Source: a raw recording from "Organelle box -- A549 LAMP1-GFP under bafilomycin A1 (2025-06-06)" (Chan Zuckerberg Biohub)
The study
Live A549 human lung adenocarcinoma cells, endogenously GFP-tagged at LAMP1, were given bafilomycin A1 (5 or 50 nM), which blocks lysosomal acidification, or the vehicle DMSO, about 3 h or 20 h before imaging. Nine fields were filmed per condition, one well each; fields of a well may overlap and are not independent replicates.

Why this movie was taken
It is one field of the uninfected, 5 nM, 3 h condition (well 05), part of a set comparing dose and treatment time; it was not chosen for what it shows. Top left: LAMP1-GFP (lysosome marker). Top right: brightfield, one plane. Bottom left: nuclear stain. Bottom right: merge, LAMP1 green, nuclei magenta. Spinning-disk confocal, 0.349 µm per pixel. Only four frames, at 3, 4.65, 5.65 and 6.65 h after treatment, so cells can move, divide or detach unseen between them. GFP is a maximum projection that may not span the whole cell depth. Contrast is fixed, with gamma 0.7; the brightest parts can saturate. Bleaching, drift and focus are uncorrected. There is no pre-treatment frame.

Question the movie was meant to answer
Do the brightness, size, number or position of LAMP1-GFP structures, or the cells and nuclei themselves, change between 3 and 6.65 h after 5 nM bafilomycin A1, and how does this compare with DMSO and the other conditions?

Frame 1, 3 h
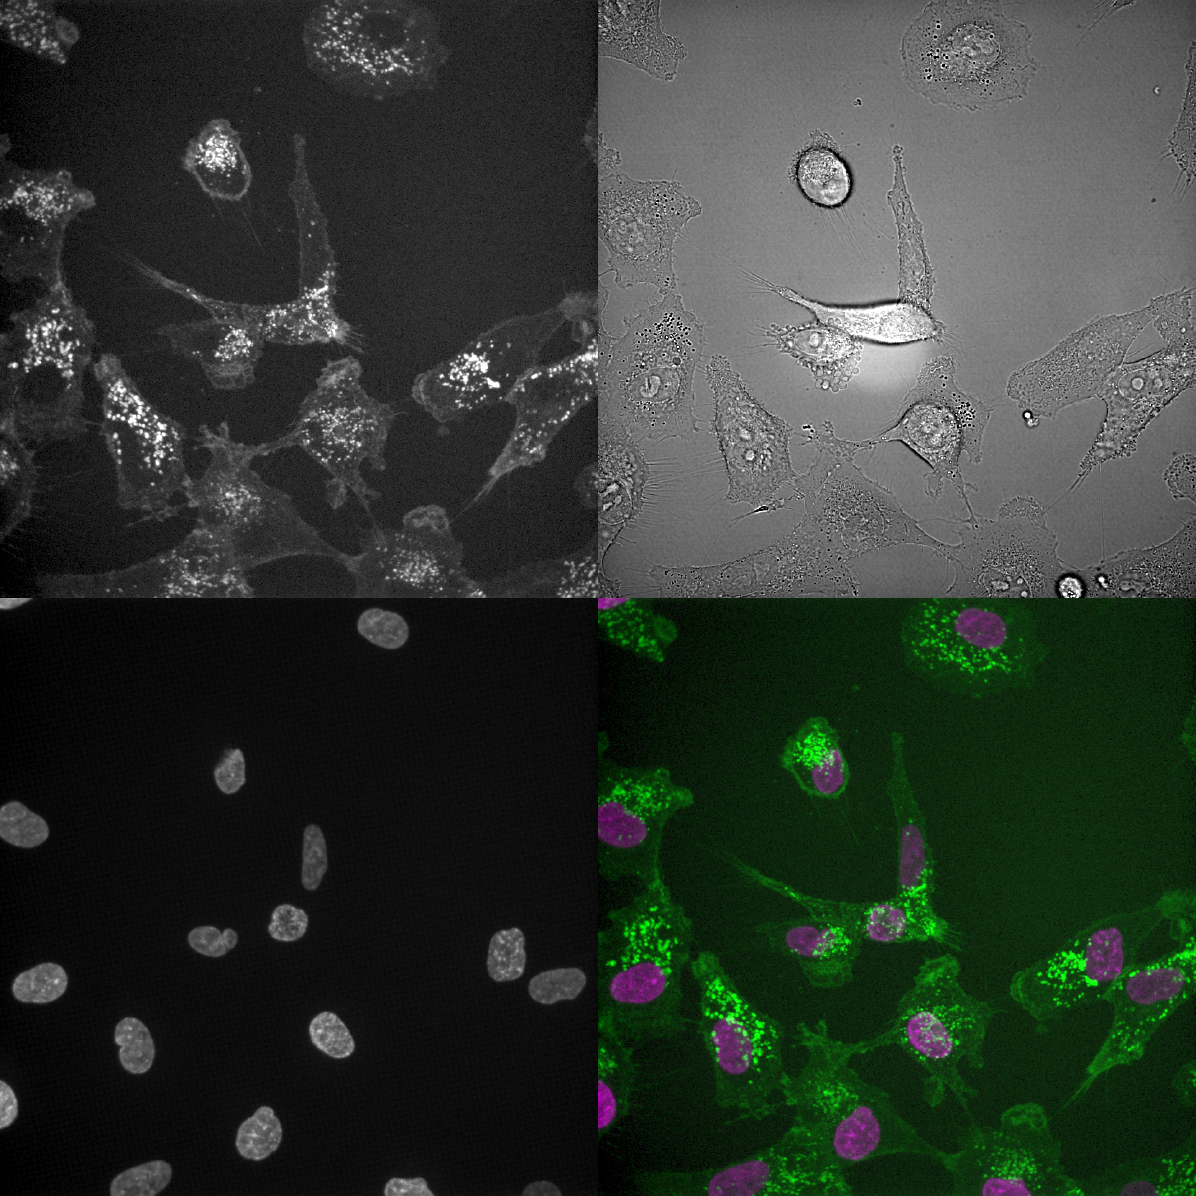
These A549 lung carcinoma cells keep their degradative machinery in lysosomes, whose membranes are rich in the glycoprotein LAMP1, here tagged with GFP at its own gene. The V-ATPase normally pumps protons into these organelles so that acid hydrolases can work, while kinesin and dynein motors set their position along microtubules. Bafilomycin A1 blocks the pump. In other cells this stalls degradation and can make lysosomes swell, accumulate or move, so the experiment asks whether 5 nM does so here. LAMP1-GFP reports membrane and position, not pH.

After 3 h of drug, the cells hold many separate LAMP1 compartments, mostly gathered beside the nucleus, with some scattered outward. The load varies: some cells pack bright, partly merging clusters, others carry finer, dimmer puncta. Fainter LAMP1 outlines cell edges, ruffles and protrusions, probably the fraction at the plasma membrane. Most cells are spread; a few are thicker or rounded, and one small cell is ringed by round blebs, where pressure has probably pushed membrane off the actin cortex. Some contain dark-rimmed granules in brightfield, possibly lipid droplets or vacuoles. Nuclei look intact; one has a small attached lobe, and another has coarse chromatin, perhaps early prophase. A DMSO field of the same age also shows juxtanuclear clusters, uneven loads, a blebbing cell and lobed nuclei, so none of these is by itself a sign of bafilomycin.

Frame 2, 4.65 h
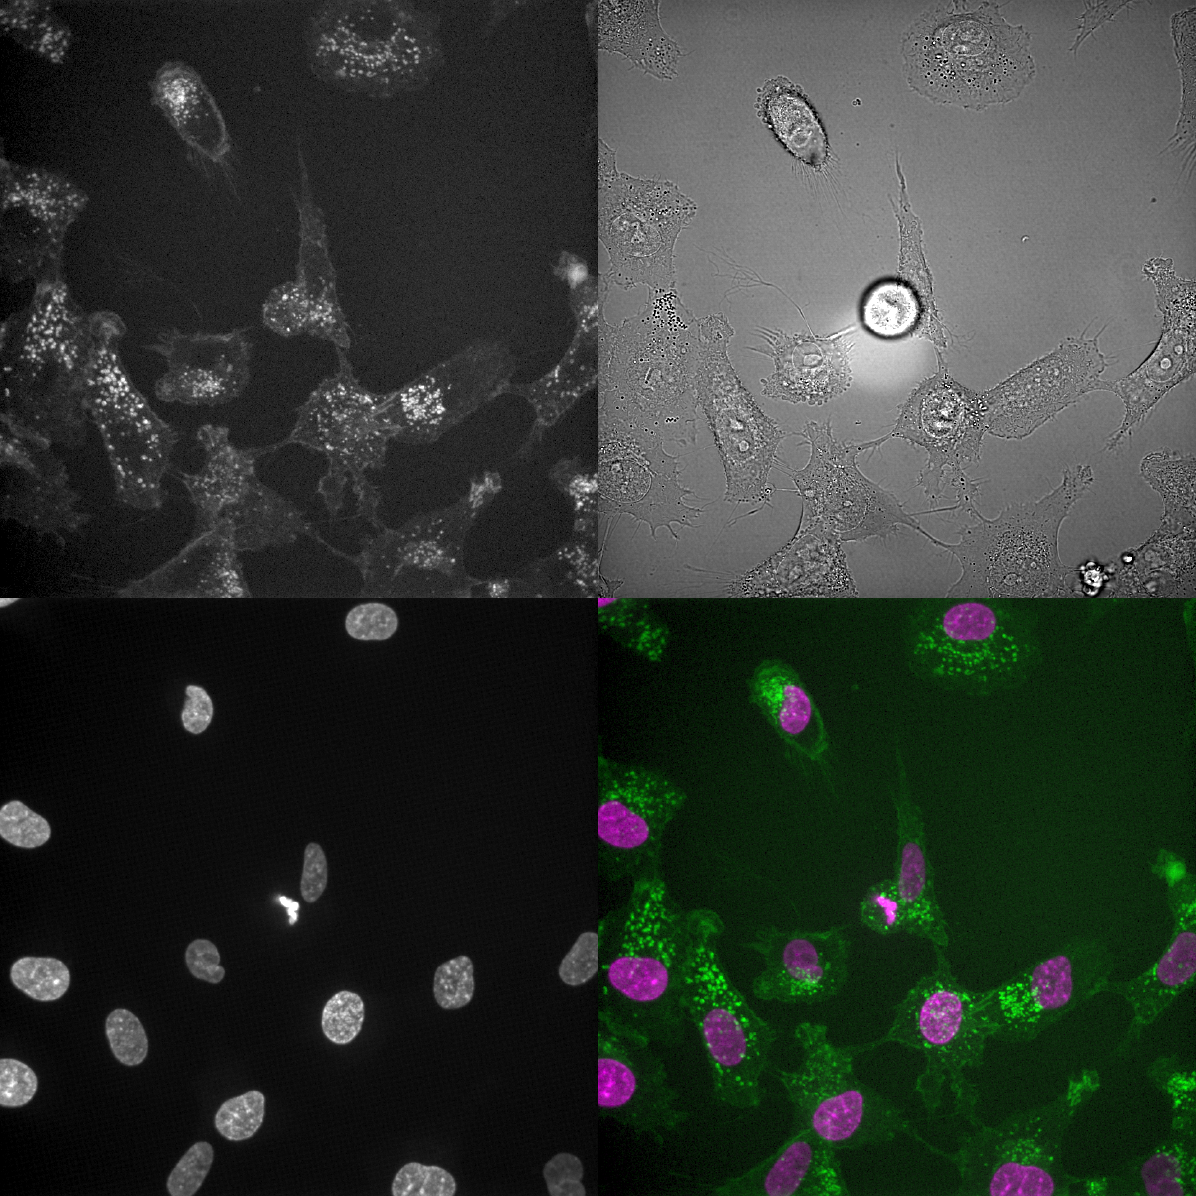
One cell has entered mitosis, so 5 nM bafilomycin did not stop at least this cell from reaching it. The cell whose coarse chromatin suggested prophase has pulled in its long process and rounded up, leaving thin retraction fibres behind, and its chromatin is now compact and intensely stained. The irregular mass fits prometaphase or an unfinished metaphase plate; apoptotic condensation is less likely because the cell is smooth and unfragmented, but this is not settled. Its LAMP1 puncta lie scattered around the chromosomes, probably because interphase microtubules have been rebuilt into a spindle, although an overlapping neighbour may supply some of them.

The other cells keep migrating: the compact cell has elongated and moved, and another has travelled to touch its neighbour, carrying its lysosome cluster beside the nucleus. The small blebbing cell has spread and keeps only a fringe of small blebs. The brightest LAMP1 structures have lost about 30% of their signal, with no clear general swelling or relocation. A DMSO field fades by about as much over this interval and the puncta have not blurred, so bleaching is likelier than drug-driven LAMP1 loss or defocus. Many interphase nuclei already stain brighter, probably from continued dye uptake, as in DMSO. Granular, blebbed material near the lower edge carries LAMP1 but no visible nuclear stain, so it may be a fragment or the remains of a dying cell.

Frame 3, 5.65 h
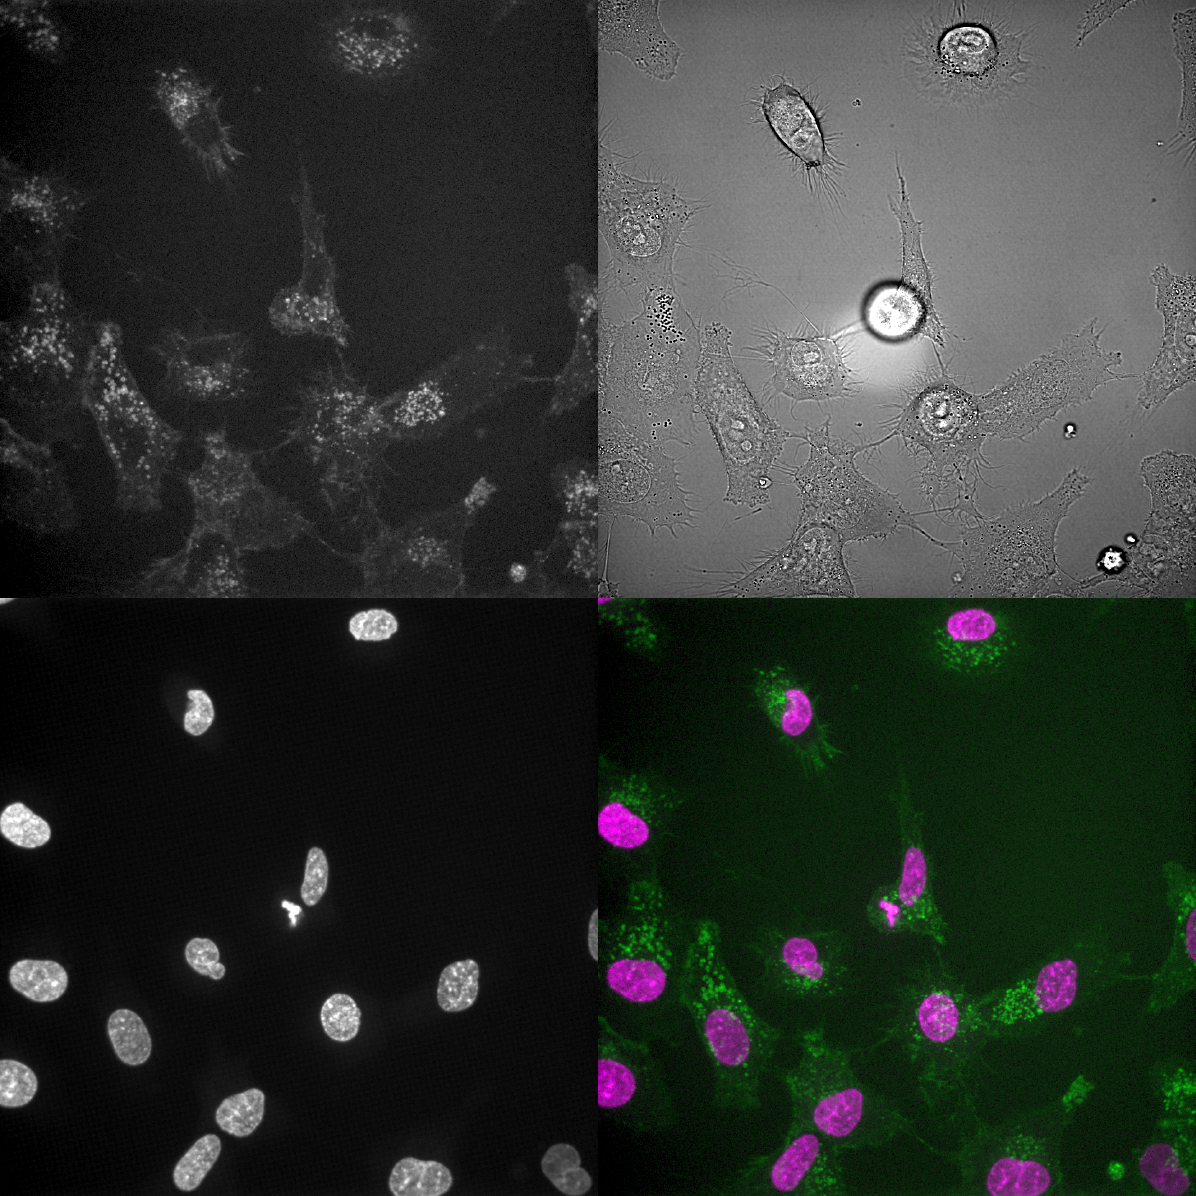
Across the field, cell margins have turned from ruffled or blebbing to spiny, with filopodia or retraction fibres, so the balance of actin protrusion, myosin contraction and adhesion has shifted. Some cells also contract: the broadly spread cell at the top has drawn its body into a thick dome around the nucleus, with radial fibres left over its former footprint. Its nucleus has shrunk in outline by nearly a fifth; its LAMP1 puncta now sit closer in, probably carried by the shrinking cytoplasm rather than sorted by motors. The wrinkled, coarser nucleus could mean contraction or early prophase. The small cell that was blebbing keeps its spread area but now bears fine spikes instead. A DMSO field shows the same turn to spiny edges by this time, so bafilomycin is not required; repeated light, the DNA dye or a culture change are better candidates.

The mitotic cell is still round, with compact, irregular chromatin and no separated chromosome sets. Staying there for an hour suggests delayed chromosome alignment, perhaps with the spindle checkpoint active, but dying in mitosis is not excluded.

The brightest LAMP1 structures are down to about half their starting signal, without clear swelling, while most interphase nuclei stain about twice as brightly as at 3 h, probably through continued dye uptake. DMSO cells change by similar amounts in both signals, so neither is evidence of a drug effect.

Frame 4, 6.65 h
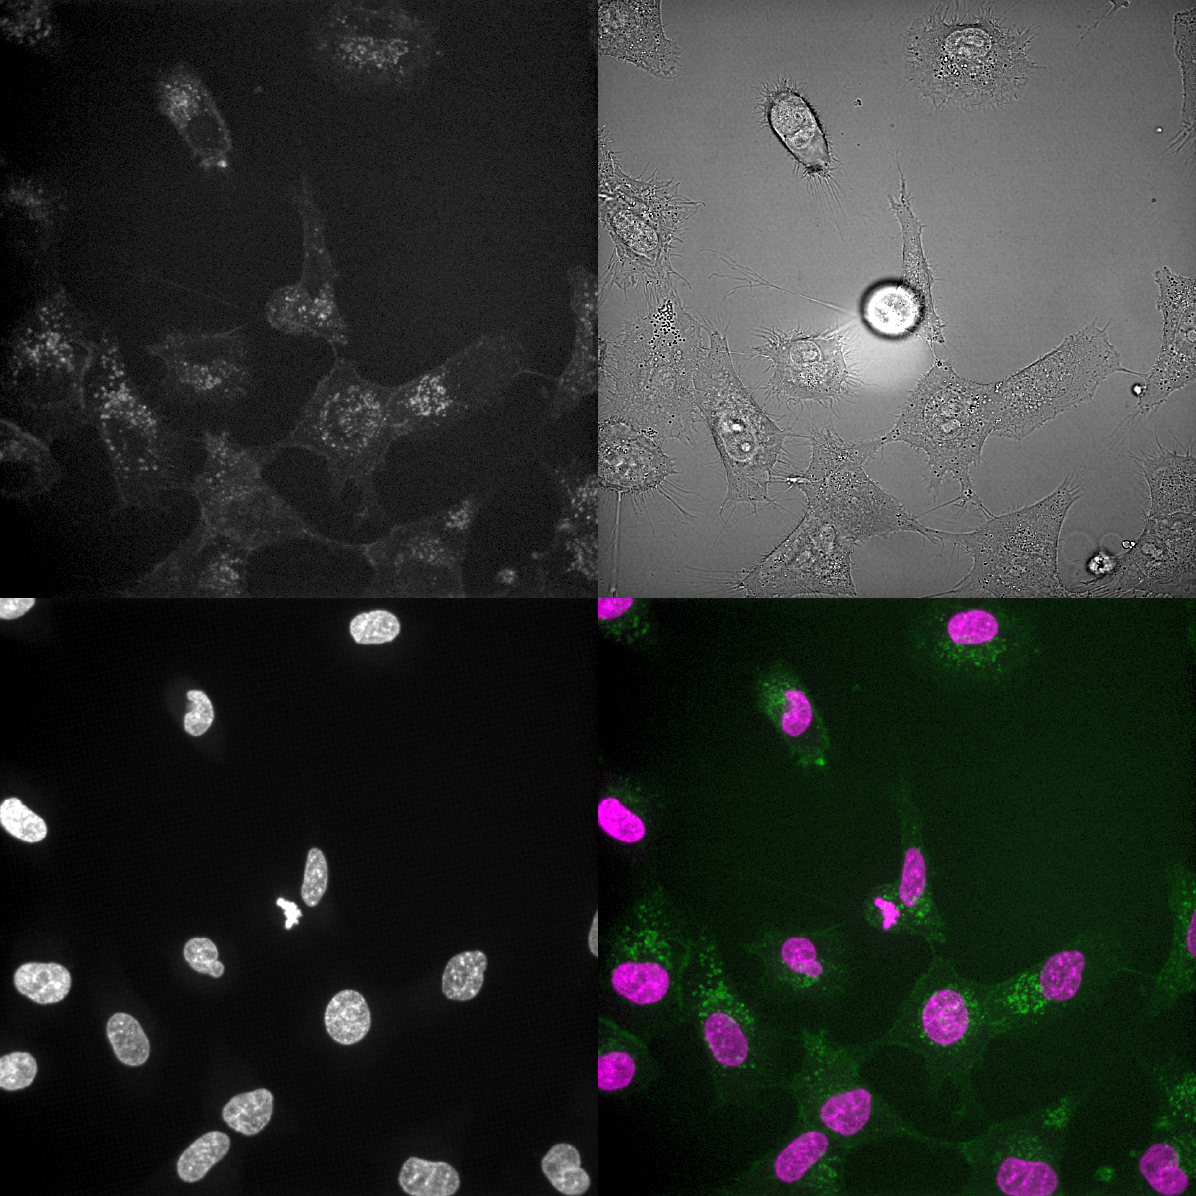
Several cells have re-spread, so the earlier contraction was at least partly reversible rather than a steady decline. The top cell has flattened from its thick, contracted form into a wide, spiny-edged disc. Its nucleus has regained part of its area and its chromatin has condensed no further, which argues against the early prophase I suggested. The central cell has also flattened, and its nuclear outline is about 25% larger, probably because the spread cell presses it flatter. Meanwhile, two cells at the left have drawn in and become spinier. Cells are therefore contracting and spreading out of step, perhaps as part of migration.

The mitotic cell remains round, its chromosomes an irregular clump with projecting arms and no anaphase. Two hours in this state strengthens the case for a prometaphase delay. In human RPE1 cells, strong blue light alone delays chromosome alignment and prolongs mitosis (PMC10620154), so light is a real alternative to bafilomycin or the DNA dye, and one cell cannot say which.

The brightest LAMP1 structures have faded to about 40% of their starting signal, without obvious swelling or shared relocation. A DMSO field fades to a similar level and keeps its spiny edges, so neither the dimming nor the spiny margins can be credited to 5 nM bafilomycin.

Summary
Lysosomes receive cargo, degrade it with acid hydrolases and travel along microtubules. LAMP1 marks their membranes and some late endosomes, but does not report pH. At 3 h, A549 cells held many separate LAMP1 puncta, mostly beside the nucleus, with loads that differed widely between cells. By 4.65 h, one cell with coarse chromatin had rounded up and condensed its chromosomes, while another had migrated to touch its neighbour, its lysosome cluster still beside the nucleus. The rounded cell showed no anaphase at 5.65 or 6.65 h, consistent with prolonged mitosis. By 5.65 h, cell margins that had been ruffled or blebbing had become spiny, and a few cells had contracted. By 6.65 h, the top and central cells had spread again while two cells at the left drew in, so the contraction was partly reversible and out of step. LAMP1 puncta dimmed from frame to frame but mostly kept their perinuclear bias, while nuclear stain about doubled. Apart from LAMP1-positive debris without visible nuclear stain at the lower edge, most cells in view stayed attached with intact nuclei.

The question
Partly answered. The brightest LAMP1-GFP signal falls to about 40% of its starting level, but one DMSO field at the same times falls to about 44%, and the one 50 nM, 3 h field looked at to about 41%. Puncta do not broaden, so bleaching is the likeliest cause, though a shared real loss is not excluded. Detectable puncta fall by about a quarter (about a third in DMSO), probably because faint ones drop out. Their size hardly changes, and their signal-weighted distance from the nucleus ends near 6 µm in both, so neither shows an effect of 5 nM. Nuclear stain about doubles here and rises at least as much in DMSO, while typical nuclear area holds steady. DMSO cells also turn spiny by 5.65 h. Dose and time may matter: the 50 nM, 20 h field has fewer tight clusters and stronger diffuse and cell-edge LAMP1. Yet in the 20 h DMSO field most cells round up and bleb by its third frame, so stress during filming, or another well problem, can harm cells without drug. One field per comparison and no pre-treatment frame leave small effects of 5 nM unresolved.

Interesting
1. The mitotic cell keeps an irregular chromosome mass from 4.65 to 6.65 h. In another field of the same well, a cell with a neat metaphase plate at 3 h later re-spreads with one chromatin mass and no visible separation, perhaps leaving mitosis undivided. I am fairly sure neither visibly divides, but unsure why: the DMSO field from 3 h held no clear mitosis to compare, and strong blue light alone can delay chromosome alignment (PMC10620154). Filming tubulin and chromosomes every few minutes, with DMSO and dye-free or low-light controls, would test this.

2. The elongated upper cell has a nucleus flattened on the side facing its LAMP1 cluster at 3 h and clearly notched there from 4.65 h onward. The centrosome, with dynein-delivered lysosomes around it, may occupy or help form that indentation. The association is moderately clear, but its cause is a guess. Z-stacks with centrosome and lamin markers, then brief nocodazole or dynein inhibition, would test it.

3. Neighbouring cells carry very different LAMP1 loads at 3 h, and the right-hand cell keeps a compact cluster through 6.65 h while others stay dispersed. DMSO cells vary as well, so drug response is not needed to explain it; cell-cycle stage or lysosome biogenesis could. I am confident in the variation, but not its origin. Tracking cells from before treatment with a pH probe and cell-cycle reporter would separate these.

